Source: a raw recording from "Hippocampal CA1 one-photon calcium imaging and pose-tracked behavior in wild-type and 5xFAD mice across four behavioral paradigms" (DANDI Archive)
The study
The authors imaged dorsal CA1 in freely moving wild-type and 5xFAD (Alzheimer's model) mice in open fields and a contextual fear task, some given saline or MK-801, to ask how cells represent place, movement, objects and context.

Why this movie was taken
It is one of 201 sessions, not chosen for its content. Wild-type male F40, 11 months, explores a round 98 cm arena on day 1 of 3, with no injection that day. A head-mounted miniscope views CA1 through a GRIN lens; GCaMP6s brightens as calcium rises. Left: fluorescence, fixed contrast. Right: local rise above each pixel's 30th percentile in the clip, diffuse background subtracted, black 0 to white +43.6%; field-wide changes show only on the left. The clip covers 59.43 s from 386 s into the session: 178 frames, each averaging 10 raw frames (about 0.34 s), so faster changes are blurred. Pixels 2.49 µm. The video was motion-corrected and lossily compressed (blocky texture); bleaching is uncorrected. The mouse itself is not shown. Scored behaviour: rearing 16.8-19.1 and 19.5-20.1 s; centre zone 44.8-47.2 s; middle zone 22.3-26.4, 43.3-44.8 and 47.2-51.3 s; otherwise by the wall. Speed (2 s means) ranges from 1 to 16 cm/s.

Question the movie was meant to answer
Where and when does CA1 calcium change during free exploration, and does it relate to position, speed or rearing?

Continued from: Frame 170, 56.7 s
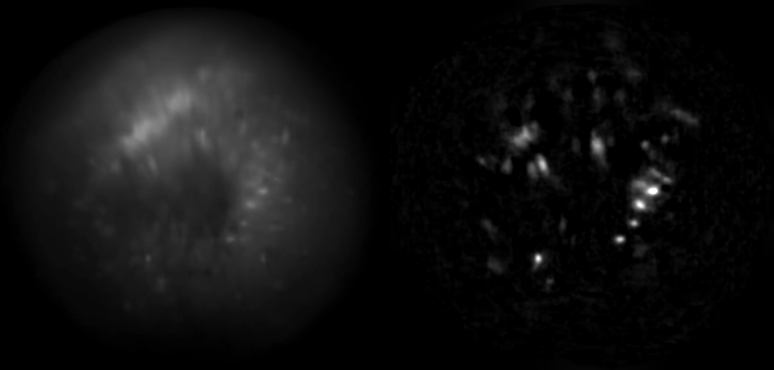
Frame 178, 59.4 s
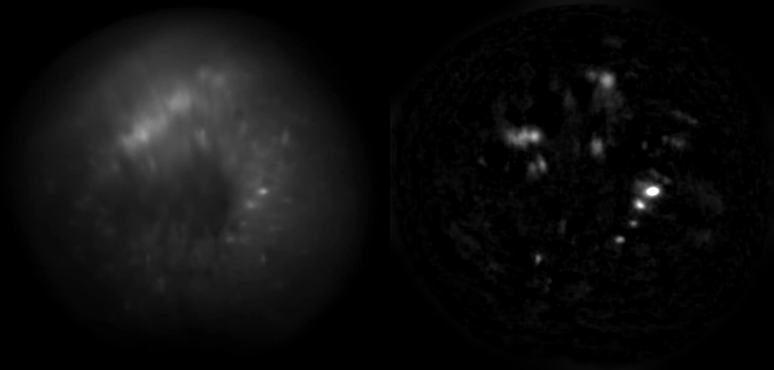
Most CA1 neurons recruited by the last wave are now clearing calcium, while one far-side cell probably kept firing well beyond them. The lower-field cell, the pair under the patch's flank and the elongated cell beside the patch all dim progressively to 59.4 s. The intense far-side cell instead enlarges, and its raw fluorescence, which is not clipped, keeps rising until about 58.5 s and then levels off, while its lower neighbour fades only slightly. So long a rise needs repeated spiking, and scattered light from a stronger source would explain the enlargement. Whatever aligned their onsets, their spiking durations differed.

Two new signals build meanwhile. Beyond the elongated cell, a soma-sized spot emerges from haze at about 58.1 s and strengthens to 59.4 s. Within the patch, the end of the flank nearer that cell brightens over the same period as other parts weaken, supporting separate sources. The mouse stays by the wall, almost still and without rearing. Over the minute, activity changed within zones as well as around crossings, and both while running and at rest; testing place or speed tuning of single cells needs the animal's path and repeated visits.

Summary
Dorsal CA1 pyramidal neurons combine input from CA3 and entorhinal cortex, while inhibition keeps firing sparse. Spike bursts admit calcium, and GCaMP6s reports it with slow decay. Throughout this minute, a few scattered cells were active at a time, and membership kept changing. Early on, one large patch dominated; its parts peaked in turn (1.3 and 2.0 s), and it lost nearly all its relative rise by 26.2 s. Nearby cells took turns firing, and one cell beside it cleared calcium unusually slowly. Several sites lit almost together at 7.7-8.4 s as the mouse sped up, and some of them again at 27.2-28.9 s. Different cells appeared around the rear (18.5 s) and the middle-zone visit (22.3-26.4 s). Activity narrowed while the mouse stood almost still (30-38 s), then a wave began at 40.0-41.6 s with its fastest run. A far-side cell fired strongly late in the centre visit (47.0-49.0 s), and another wave came at 55.4-56.7 s at near rest. By 59.4 s most of its cells were clearing calcium.

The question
Partly. The movie clearly shows where and when calcium changes: at scattered soma-sized sites across the field, usually with staggered onsets (compare 7.4, 26.2, 47.7 and 59.4 s). Speed has the clearest relation, and it is field-wide. Away from the patch, raw fluorescence rose with running and fell at rest (rank correlation about 0.75 over 2 s means; about 7% higher above 4 cm/s after 12 s). The same relation appears in two other wild-type mice. It could be diffuse activity in CA1 processes, but focus, head motion or blood flow could contribute. New transients at single sites were only somewhat more frequent during movement (about 2.6 against 1.7 per second), not beyond chance, and turnover continued at 1 cm/s (30-38 and 55-57 s). Active sets changed around zone crossings (22.2-28.9 and 46.3-47.7 s), compatible with place fields, but also within the wall zone, so zone alone does not explain them. Some cells appeared during rearing (18.5 s), but one strengthened again without a rear (24.8-26.2 s). Too few visits and rears occurred to test place or rearing.

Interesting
First, the patch fades over roughly 25 s, far longer than GCaMP6s decay after a single burst. At the start it spans about 280 by 200 µm, its core is pinned at the top of the recorded range until about 6 s, and activity shifts between its parts. It could be prolonged firing in clustered neurons, overexpressing cells, glial calcium if glia express the indicator, or the tail of an aberrant calcium microwave, a plateau-like event 200-300 µm wide described after viral indicator expression in CA1 [PMC11265795], there under another promoter. I am confident of the decline, not its source; its onset precedes the clip. Unsaturated two-photon imaging and histology could identify it.

Second, well-separated cells switch on within about a second at 7.7-8.4, 41.0-42.0 and 55.4-56.7 s, without a zone crossing or rear. The first two come as the mouse accelerates, and the set at 8 s partly recurs near 28 s, again at about 9 cm/s. The last recruits different cells at near rest, so one mechanism may not fit all: running-related drive for the first two, perhaps ripple-like synchrony for the last. CA1 ensembles can synchronise in both states [PMC12517686]. Confidence is moderate for the later waves and low for the first, where focus may have shifted. Field potentials, full-rate imaging and shuffled event times would test this.

Third, the cell beside the patch peaks at 4.0 s and takes about 12 s to lose half its signal, against about 3-6 s for most other cells measured. Clipping exaggerates its plateau, but slow decay alone is unlikely. It could reflect a long dwell in a place field or a tonically firing interneuron; most CA1 parvalbumin and somatostatin cells rise with running speed [PMC10808551], yet this one falls steadily through the later runs, so confidence is low. Spike inference and interneuron labelling would separate these.

